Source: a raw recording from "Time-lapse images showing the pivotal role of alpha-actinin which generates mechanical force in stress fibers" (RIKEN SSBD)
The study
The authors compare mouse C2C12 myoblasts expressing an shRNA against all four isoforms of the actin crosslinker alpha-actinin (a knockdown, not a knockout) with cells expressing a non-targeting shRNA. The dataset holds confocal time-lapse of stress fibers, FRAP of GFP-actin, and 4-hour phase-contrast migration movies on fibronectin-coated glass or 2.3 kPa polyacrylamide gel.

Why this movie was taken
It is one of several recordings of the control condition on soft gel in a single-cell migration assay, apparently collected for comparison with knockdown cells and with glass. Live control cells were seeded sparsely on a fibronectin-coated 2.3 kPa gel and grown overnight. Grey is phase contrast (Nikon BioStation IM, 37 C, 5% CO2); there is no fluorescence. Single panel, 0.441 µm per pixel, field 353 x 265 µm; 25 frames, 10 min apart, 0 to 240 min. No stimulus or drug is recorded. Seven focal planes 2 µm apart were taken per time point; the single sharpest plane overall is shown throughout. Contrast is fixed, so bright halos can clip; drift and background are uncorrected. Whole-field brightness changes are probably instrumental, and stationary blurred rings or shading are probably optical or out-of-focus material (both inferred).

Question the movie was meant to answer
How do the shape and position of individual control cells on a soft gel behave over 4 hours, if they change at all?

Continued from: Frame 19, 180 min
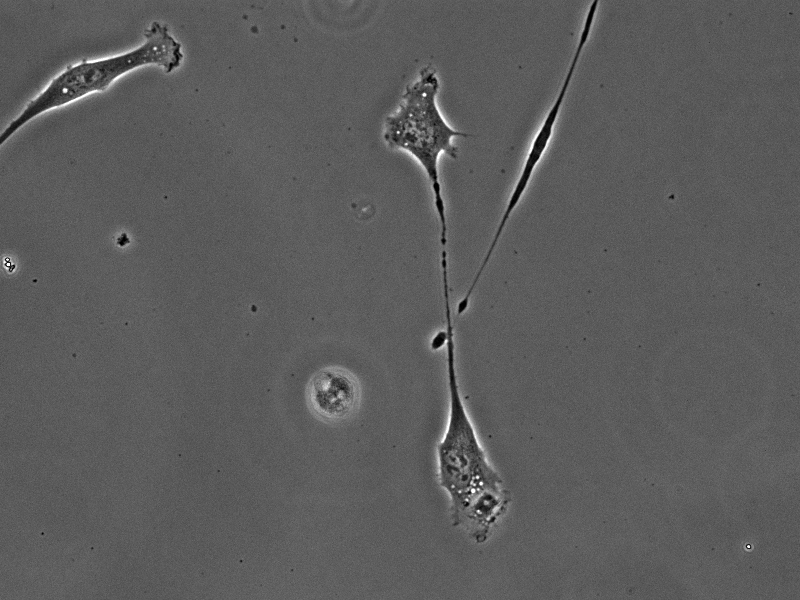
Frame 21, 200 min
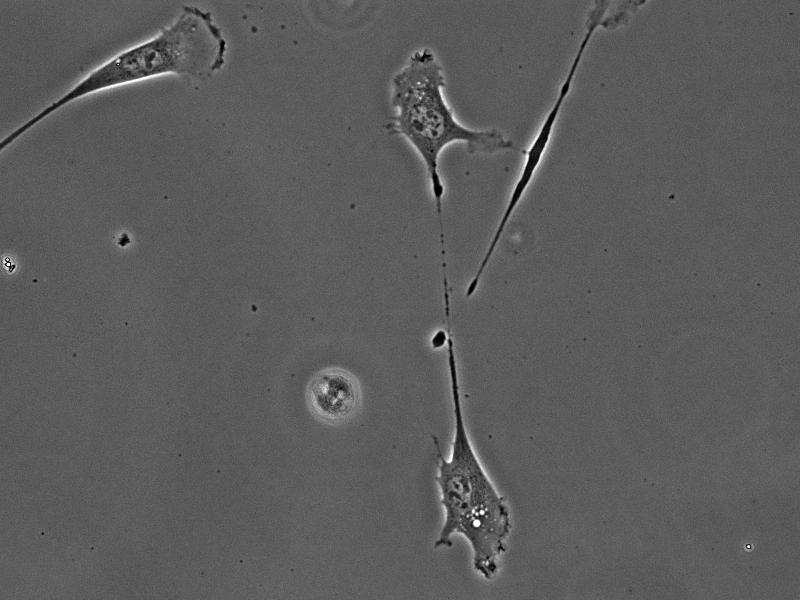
The daughters repolarise independently while the tether between them drains, and a thread probably still joins them. The tether, about 60 µm long, has broken up by 200 min into a line of small dots, but a faint strand can still be followed across its widest gap, beside the upper sister, and the line stays straight. The sister's stump gathers into a dark knob, as if cytoplasm is leaving the thread for the cell bodies. Abscission cannot be called complete.

The tail daughter's nucleus advances about 12 µm and its front about 17 µm, still stretching a held rear. By 190 min the old anchor clump is gone, probably absorbed or dispersed, and the front has already split into two lobes, which persist at 200 min. One vesicle is now larger than the rest, suggesting macropinosome fusion.

The upper sister has not settled on one front: its thin side fibre becomes a fan-tipped arm between 190 and 200 min, apparently touching the neighbour's process. That process's tip retracts about 8 µm as a thin lamella enters near its far end.

The broad neighbour's daughter extends its front first, then its nucleus catches up, advancing about 26 µm overall.

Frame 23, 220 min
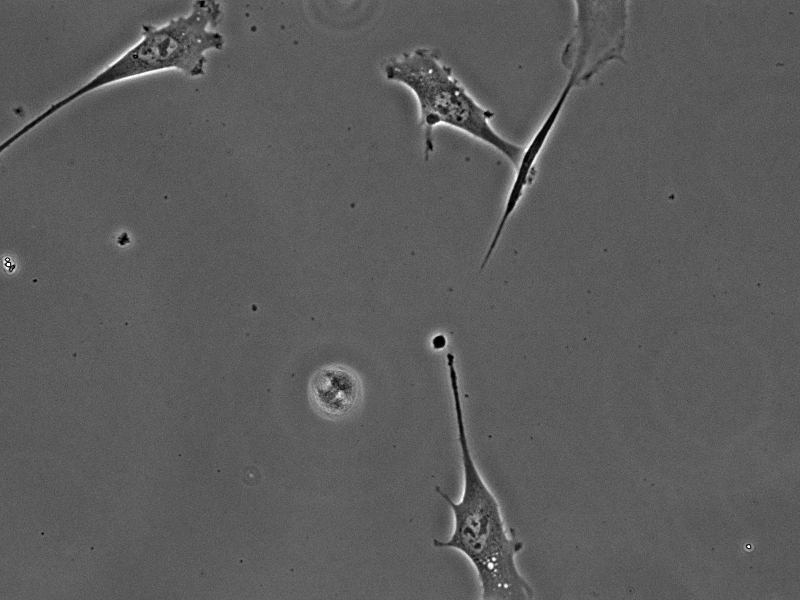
The last link between the daughters breaks between 210 and 220 min. The dotted trail first stretches from about 60 to 90 µm, its beads spreading apart along a thread that is still faintly visible between them at 210 min, so the beads hang on a strand under tension rather than sitting as remnants on the gel. By 220 min the trail is gone, leaving a short knobbed stub on the upper sister and a knob at the tip of the tail daughter's tail, drawn in by about 4 µm. Whether the membrane was cut or pulled apart cannot be seen.

The upper sister swings its long axis toward the neighbour's process as its nucleus shifts about 14 µm. Its arm meets the process and by 220 min a ruffled edge shows on the far side, so contact does not stop protrusion. The process's tip withdraws about 10 µm and loses its bulb, while a broad lamella advances at its far end.

The tail daughter's nucleus advances a steady 18 µm or so, its front leaving the field. The broad neighbour's daughter moves its nucleus about 10 µm, but its front stalls and splits into ruffled pads.

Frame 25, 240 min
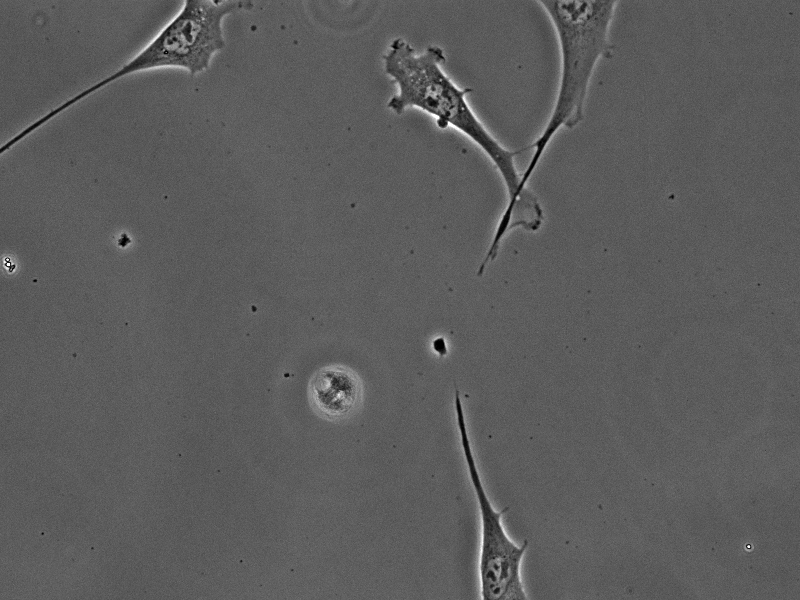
The separated daughters now use their adhesions differently: the upper sister is stretched between two fronts, while the tail daughter finally frees its rear. The upper sister's arm crosses the neighbour's process and opens a ruffled fan about 14 µm wide beyond it, so contact does not stop protrusion. Its nucleus nevertheless shifts about 5 µm the other way, behind new ruffled pads, and the cell lengthens to about 100 µm, so the two fronts nearly balance. A taut thread to the process suggests residual adhesion. Its tether stub shortens until only the knob remains against the body, probably being reabsorbed.

The tail daughter's nucleus advances about 22 µm and its tail tip about 15 µm, losing its knob and the longer spikes along one flank, as expected when rear adhesions release.

The process's owner brings its nucleus into view and its lamella along the process. The process's tip retracts about 8 µm, then re-extends frayed, so it is probably a leading process.

Over 4 hours this control cell polarised, divided and yielded two motile daughters; alpha-actinin's role needs the knockdown comparison.

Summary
Crawling in this myoblast appears to depend on protruding fronts pulling against a firmly held rear. No molecules were imaged, so the roles of actin, myosin and integrins come from other work. From 0 to 50 min the control cell advanced toward its three arms, which competed until one collapsed abruptly, while its tail stayed anchored. It slowed and slimmed by 80 min, its nucleoli fading between 70 and 80 min. At 90 min it withdrew its front but kept its tail, rounded by 100 min, and cleaved across the tail axis by 110 min.

By 130 min both daughters were respreading. The one on the tail turned the mother's rear into its own front and crawled away; its sister spread at the opposite pole. They stretched a beaded tether, with a thread still detectable in places at 210 min, that disappeared by 220 min. By 240 min the tail daughter was drawing in its rear, while the sister had fronts at both ends, one crossing a neighbour's process. The broad neighbour divided almost simultaneously.

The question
The movie answers partly. Shape and position clearly change: the mother's nucleus moved about 40 µm by 80 min, mostly before 50 min (0 and 80 min frames), as the cell went from three-armed to spindle-shaped. Its daughters changed from compact to elongated, with net nuclear displacements of roughly 130 µm (tail daughter) and 45 µm (sister) between 130 and 240 min.

Mitosis interrupts the trace from about 90 min, so no single cell was followed for 4 hours. The early slowing may be premitotic, contact with the neighbour's process may bias movement, and the tail daughter partly leaves the field. One recording cannot represent control cells generally or show what alpha-actinin contributes. Another control recording (Fig7E_NTonGel_0204_5) overlaps this field and includes the same cells, so it is not an independent replicate.

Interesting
1. The tail-inheriting daughter respread along the mother's rear and travelled over twice as far as its sister. Retained adhesions or deposited matrix may supply a ready track. The difference is clear, the cause uncertain, and it is not a rule: the broad neighbour's daughter also spread along an inherited tail, then reversed by 170 min and left with the tail trailing. Test: sever tails by laser at metaphase, use micropatterned fibronectin lines, and image paxillin and fibronectin.

2. The intercellular tether lasted about 100 min and thinned to beads on a thread before it vanished as the daughters pulled apart. In the overlapping recording the broad neighbour's link was gone by 160 min, within about 50 min of cleavage. Crawling force may have ruptured the thread, as in fibroblasts without a midbody (PMC5823655), or tension may have delayed an ESCRT-III cut, as in HeLa cells (PMC9730121). I am confident of the timing, not the mechanism. Test: image a membrane label, tubulin and CHMP4B while reducing traction.

3. The neighbour's process lost its foot, which compacted into a dark bead. A bead lies near that spot at 120–140 min and again from 160 to 240 min, but at 150 min it could not be told apart from a dark lump about 13 µm away, so its identity is inferred. Mitotic reshaping of the tail may have sheared off a membrane-bound fragment. Confidence is low to moderate, since the break was hidden. Test: label the two cells differently and check the bead's origin and contents.

